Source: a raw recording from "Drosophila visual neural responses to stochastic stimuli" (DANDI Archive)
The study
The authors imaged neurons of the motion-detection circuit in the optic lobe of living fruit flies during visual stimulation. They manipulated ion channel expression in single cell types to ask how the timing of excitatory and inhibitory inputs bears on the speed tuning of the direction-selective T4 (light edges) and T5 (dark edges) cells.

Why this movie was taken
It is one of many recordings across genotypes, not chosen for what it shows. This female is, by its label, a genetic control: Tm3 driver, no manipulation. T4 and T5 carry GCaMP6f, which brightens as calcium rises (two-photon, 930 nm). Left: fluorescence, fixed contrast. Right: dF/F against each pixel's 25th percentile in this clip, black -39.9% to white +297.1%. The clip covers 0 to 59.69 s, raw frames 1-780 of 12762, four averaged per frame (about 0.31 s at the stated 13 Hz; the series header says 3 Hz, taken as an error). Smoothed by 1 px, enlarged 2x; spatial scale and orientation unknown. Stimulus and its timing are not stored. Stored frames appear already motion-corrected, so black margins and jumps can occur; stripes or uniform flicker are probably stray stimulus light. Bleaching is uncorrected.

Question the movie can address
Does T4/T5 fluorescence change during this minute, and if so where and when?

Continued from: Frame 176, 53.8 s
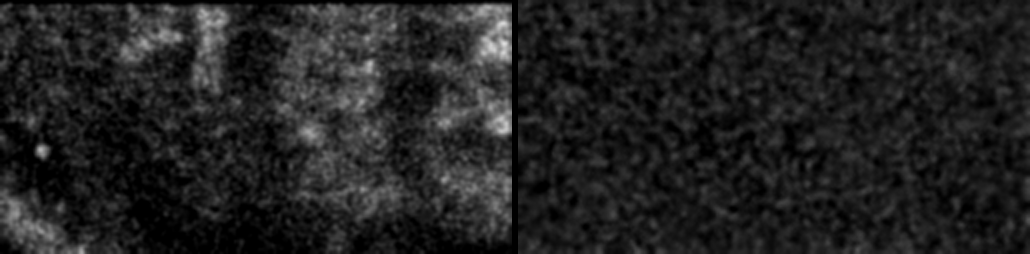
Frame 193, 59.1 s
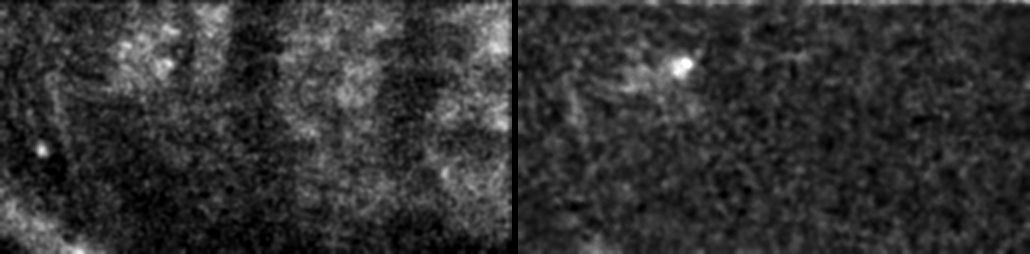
T4 and T5 processes end a lull of about ten seconds with a new sequence toward the upper margin. The background glow strengthens from about 56 s, and the corner neuropil beyond the edge punctum brightens at 57.2 to 57.8 s. At 58.2 s a clump in the dim tissue deep in the field stands about 120% above rest, at the site that was active at 10.2 and 22.2 s. By 58.5 s it has faded and weak activity lies nearer the upper margin; at 58.8 s the next stretch of dim tissue doubles its signal. At 59.1 s a compact spot beside the oblique patch is strongly raised, with weaker gains in the adjoining neuropil, as if one terminal or varicosity were driven hard and its neighbours mildly.

The edge punctum stays in place without a dark-bright dF/F pair, so calcium entry explains these steps better than movement. The narrow band rises little. Sites, order and pace match 9.8 to 11.1 s, and the glow strengthens in both, so the same bright edge has probably crossed again, exciting T4 cells tuned to its direction. Random local drive now looks unlikely.

A thin, bent process near the edge punctum also reappears, either weakly active or newly in focus. The glow's return shows that its earlier loss was not bleaching.

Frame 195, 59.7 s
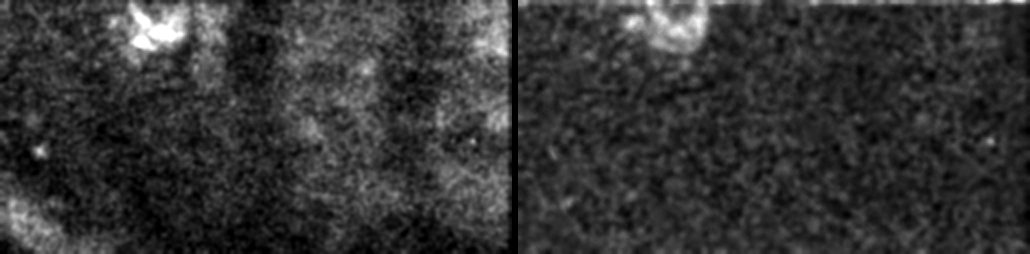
T4 and T5 processes in the oblique patch take up calcium strongly as the clip ends, and the active front moves toward the upper margin. At 59.4 s GCaMP6f brightens intensely in several lobes of the patch, while a small clump persists near the 59.1 s spot. By 59.7 s that clump and the weak gains deeper in the tissue are gone, and a lobed cluster reaching the margin carries the response, perhaps continuing beyond the field. The narrow band stays at rest beside it.

The edge punctum dims slightly and the thin, bent process disappears, so a slight focus change may contribute, but the tissue does not shift measurably. Successive drive of neighbouring retinotopic terminals or branches fits well, and the final two steps repeat those of 11.4 and 11.7 s almost exactly. The clip ends before the calcium clears.

Across the minute, T4/T5 responses were therefore of two kinds: brief fronts of activity running along particular streams of processes, separated by lulls, and one broad calcium rise over most of the labelled neuropil at about 6 to 8.5 s.

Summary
T4 and T5 compare differently timed excitatory and inhibitory inputs from neighbouring points in visual space, so motion in their preferred direction drives calcium into their processes. GCaMP6f reports that calcium with a lag of tenths of a second. Most labelled neuropil rose together at 6.0-8.5 s, by roughly 40-170%, and stayed high for about two seconds. Five ordered episodes followed, near 10-12, 22-26, 33.5-35, 46-47 and 58-59.7 s, about 12 s apart. In the first, second and fifth, activity ran from dim deep tissue toward the upper margin, ending in the oblique patch; the second also drove the central band. In the third and fourth it ran the other way, from the margin along the narrow band into deep tissue, weakly in the fourth. Between episodes the cells were mostly at rest. Brain displacements at 1.5, 7.1, 8.6, 12.0 and 40.9 s did not cause these sequences.

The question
Yes: T4/T5 fluorescence changes, both broadly (6.0-8.5 s) and as local fronts. An even background glow, equal in labelled and unlabelled tissue, also changes and should not be read as calcium. It strengthened around 10-12, 32-37 and 56-58 s and weakened around 20.5-26 and 44-49.5 s. If it is stray stimulus light, the first, third and fifth fronts answer bright edges (T4) and the second and fourth dark edges (T5). Three other flies of the dataset were active at nearly the same times, which supports a shared stimulus. True peaks at saturated sites, layer, cell identity and the stimulus itself remain unknown, so speed tuning cannot be tested.

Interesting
First, the oblique stream answered fronts moving toward the margin and the narrow band mainly those moving away, for brightening and darkening alike. They may be lobula plate layers with opposite preferred directions, each holding T4 and T5 terminals. Two other flies also reused sites for the paired episodes. Confidence is fairly high for the pattern, moderate for the cause; synchronised edges and subtype-specific drivers would test it.

Second, the central band responded at 22-26 s, when the glow weakened, but hardly at all when it strengthened. It may hold mainly T5 processes, perhaps lobula dendrites, yet it was almost silent at 46-47 s. Confidence is low; a T5-only driver would test it.

Third, the broad 6.0-8.5 s rise overlapped brain movement and had no counterpart in the three other flies. The fly's own movement or arousal may have driven it, though an unshared stimulus or defocus could contribute. Confidence is low; filming the fly during faster, volumetric imaging would test it.

